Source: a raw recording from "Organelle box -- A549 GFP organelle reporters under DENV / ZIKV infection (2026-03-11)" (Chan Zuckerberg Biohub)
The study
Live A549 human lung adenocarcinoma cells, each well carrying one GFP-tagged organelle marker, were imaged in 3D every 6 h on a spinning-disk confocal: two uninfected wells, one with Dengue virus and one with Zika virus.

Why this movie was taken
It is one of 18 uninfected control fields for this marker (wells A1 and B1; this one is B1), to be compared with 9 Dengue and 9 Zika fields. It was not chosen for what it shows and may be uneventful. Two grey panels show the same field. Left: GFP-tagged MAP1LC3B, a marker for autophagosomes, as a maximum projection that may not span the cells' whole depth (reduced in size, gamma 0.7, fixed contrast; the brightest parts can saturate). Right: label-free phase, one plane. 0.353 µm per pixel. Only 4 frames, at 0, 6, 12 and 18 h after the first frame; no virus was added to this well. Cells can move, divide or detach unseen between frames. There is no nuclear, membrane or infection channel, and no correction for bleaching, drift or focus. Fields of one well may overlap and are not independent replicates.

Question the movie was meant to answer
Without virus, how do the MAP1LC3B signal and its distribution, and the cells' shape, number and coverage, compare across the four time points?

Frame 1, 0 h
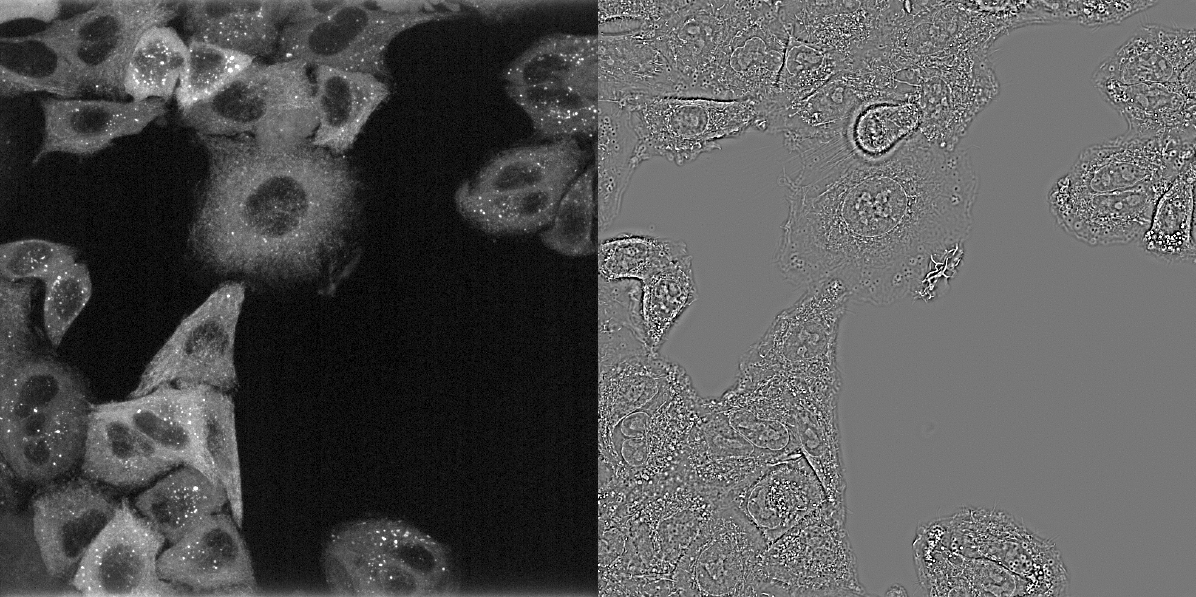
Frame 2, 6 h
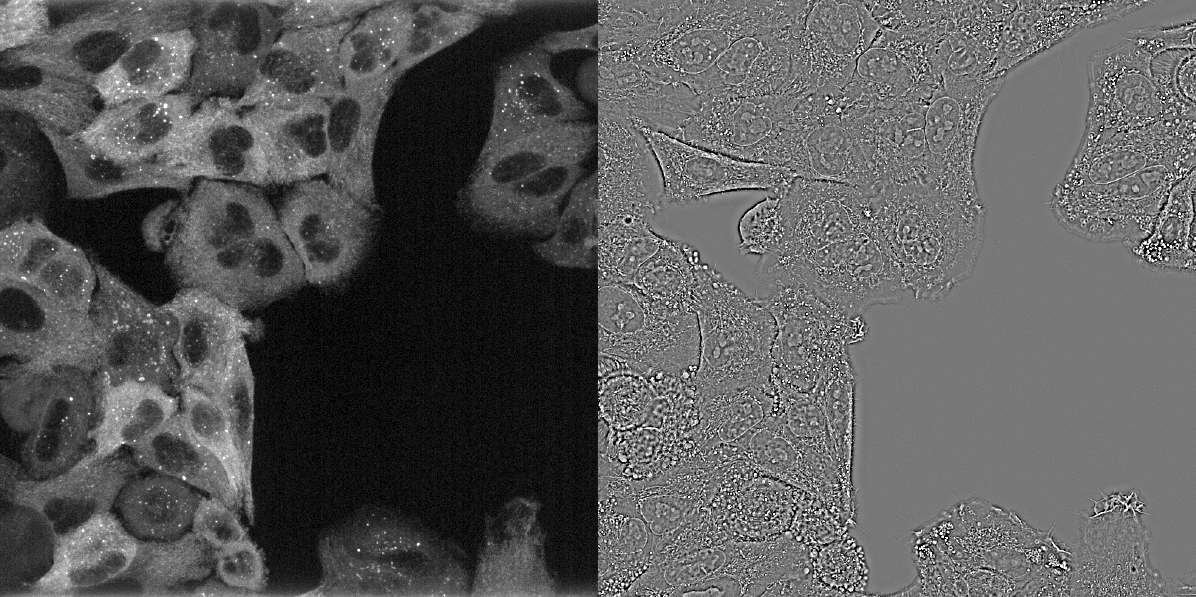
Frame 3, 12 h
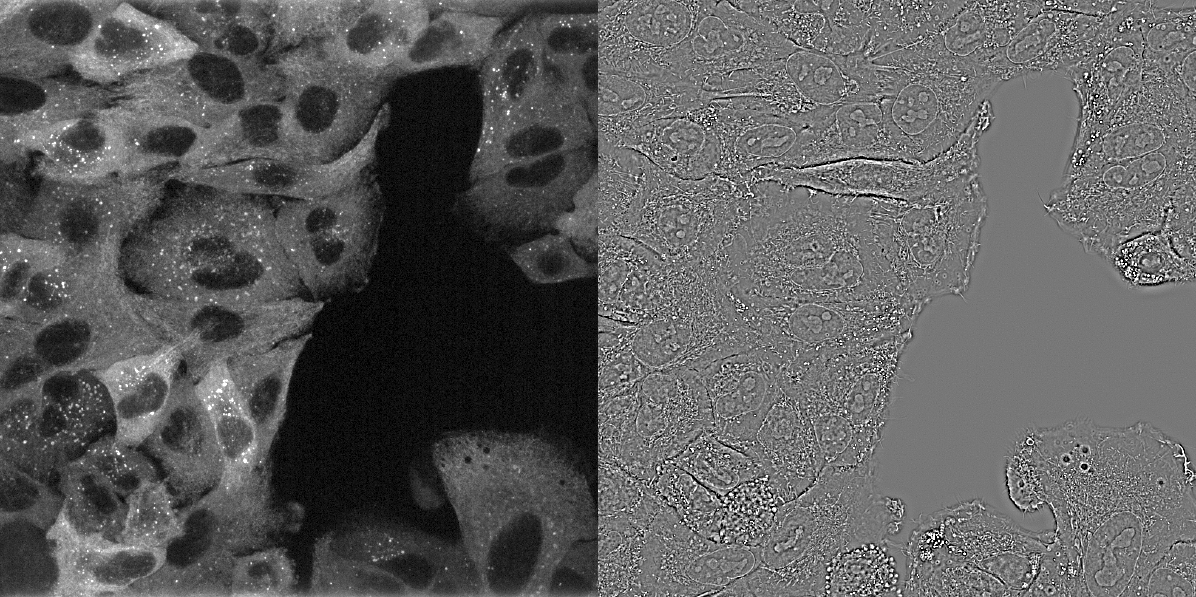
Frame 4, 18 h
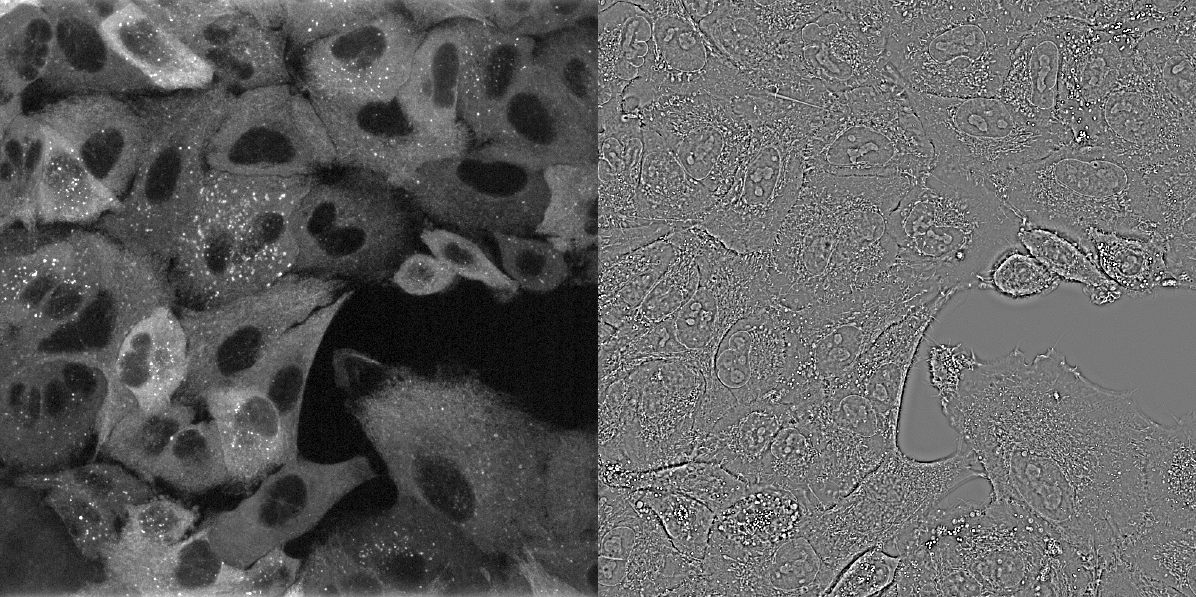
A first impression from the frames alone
One probably binucleate cell builds up many LC3B puncta while its likely sister does not. Seen: a smooth, dot-poor cell at 6 h has many small puncta around its nuclei at 12 h, and larger, brighter puncta across its cytoplasm at 18 h (earlier notes: about 3, 45 and nearly 80 bright dots). The adjacent bilobed cell loses most of its small cluster. Inference: shared medium argues against nutrient loss as the sole cause. A cell-intrinsic cause such as mis-segregation stress, damaged organelles or slowed autophagosome-lysosome fusion is possible. Puncta that enlarge and disperse, without gathering near the nuclei, would fit poor clearance or transport as well as faster formation. Identity across 6 h gaps is probable, not certain.

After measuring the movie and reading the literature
One of two likely sister cells gains autophagosomes
In one pair of neighbouring cancer cells, probably sisters from an uneven division, one went from about 1 to 53 bright autophagosome dots in 12 hours while the other stayed below 10; the cause cannot be tested here, and smaller swings occur in other cells.

The cause of this change cannot be tested here: the division was not filmed and there is no DNA, lysosome or flux readout. The evidence is one pair of cells in one movie.

At 0 h the site holds one giant cell with a single large nucleus and few LC3 dots. At 6 h two abutting smooth cells with multilobed nuclei lie there. Their summed area (2192 against 2295 µm²) and GFP (3251 against 3419) match the earlier cell. An unequal division is likely, but inferred.

The larger cell then shows 1, 27 and 53 dots at 6, 12 and 18 h; its neighbour 1, 7 and 2. The rise holds at every threshold. The neighbour's loss does not: 11 to 10 at a looser one, with diffuse GFP falling too. The dots brighten but do not measurably widen or lie farther out than the cytoplasm, so the first reader's specific support for poor clearance or transport is gone.

Could the imaging have made it? The maximum projection may miss depth, GFP is reduced in size, and dim dots at 6 h are mostly missed. A 1.5 px blur would hide most of the 18 h dots. But nuclear edges are about equally sharp at 6 and 12 h, and the neighbour sharpens more without gaining dots. Focus may add to the later rise; it is unlikely to cause the first. Cells around the pair stay flat.

How unusual is it? Three traced comparison cells swing too: 19/5/33/13, 53/47/16 and 7/10/32 dots. Yet the target's swing, 0.7 to 39 dots per 1000 µm², exceeds all three. Its centre rises 0 to 17 per disc, and only 0.9% of 977 overlapping disc positions rise by 15 or more in 12 h. Such rises appear in 4 of 6 movies, this one included, with cell movement as a confound. So the change is at the high end of a range, not outside it. No second sister pair diverging this far was found by eye in 5 other movies.

Nearest in print, PMC6195570 shows LC3-GFP rising in daughters of abnormal mitoses under TTFields, and in 16% of untreated dividing cells. Autophagosome synthesis also resumes after mitosis. Left as new is one unperturbed A549 pair in which only the larger cell rises.

I commit to cell-to-cell variation with post-division recovery (55%), with mis-segregation stress the main rival (25%). Against my reading: the size of the rise, the sister's failure to follow, and a mother already poor in dots.

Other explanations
1. Mis-segregation or aneuploidy stress raising autophagy in the larger daughter (about 25% as main cause). For: multilobed nuclei, unequal split, unusual size of the rise; precedent under TTFields (PMC6195570) and in trisomic cells (PMC8253785). Against: both cells have abnormal nuclei and 1 of 2 responds. Test needed: DNA label and many such pairs; cannot be run.
2. Slowed fusion or clearance (about 10%). For: PMC8253785 cites work in which degradation seemed impaired soon after mis-segregation. Against: dots do not widen or move away from the nuclei, which is weak evidence near the pixel limit. Test needed: tandem LC3, bafilomycin; cannot be run.
3. Focus or projection depth (under 5% for the main effect). For: edges sharpen in both cells over time, and dim dots at 6 h are missed. Against: equal sharpness at 6 and 12 h while dots go 1 to 27; the neighbour sharpens more without a rise. Test needed: full z-stacks, not available.
4. Wrong identity across gaps or an overlapping dotty cell (about 5%). For: 6 h gaps, changing nuclear shapes. Against: position, shared border and bilobed partner persist.
5. Nutrient loss or field-wide change: not supported; surrounding cells 8.8/7.4/7.1.

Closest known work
Nearest: PMC6195570 (opened at passages). Same: time-lapse LC3-GFP in single cancer cells, rises in daughters of abnormal mitosis, and in 16% of untreated dividing cells. Differs: U-87 MG, TTFields-induced; divergence between sisters is not the stated result in the passages read. Left as new: one unperturbed A549 pair in which only the larger cell rises.
PMC7138195 (opened). Same: autophagosome synthesis stops in mitosis and resumes after. Differs: no sister comparison.
PMC5129964 (opened at passages). Same: fewer LC3 puncta in mitosis; flux varies over the cell cycle. Differs: mostly population assays; warns of GFP quenching.
PMC8253785 (opened at passages). Same: extra chromosomes raise LC3 puncta. Differs: stable trisomic lines.
PMC13455339 (not opened, abstract opening only). Autophagy in paclitaxel-induced polyploid giant cells; no sister pairs mentioned there.

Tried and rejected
Field-wide rise: rejected; whole-field density 11.3/7.6/9.4/9.0 per 1000 µm², surrounding cells flat.
Saturation: rejected.
Threshold dependence: the target's rise holds at z>4 to z>10; the neighbour's loss does not hold at z>4.
'Larger' dots and measured dispersal: not supported.
My own first reading, that the swing is unexceptional: withdrawn after a check, where it ranks in the top 1% of local 12 h rises.
Neighbouring-disc contrast: 20 or more dots in 0.13% and 15 or more in 1.3% of 5512 overlapping disc pairs; not read as a sister test because lineage is unknown.
The 0 h nucleus segmentation in a check (94 µm²) caught only part of the nucleus by eye and was not used.
Other pair: uninfected1_4 goes 9/9 to 22/16 at 12-18 h, mild, lineage uncertain.
Searches for sister-cell autophagy divergence found no direct report; they cover only open titles and abstracts.

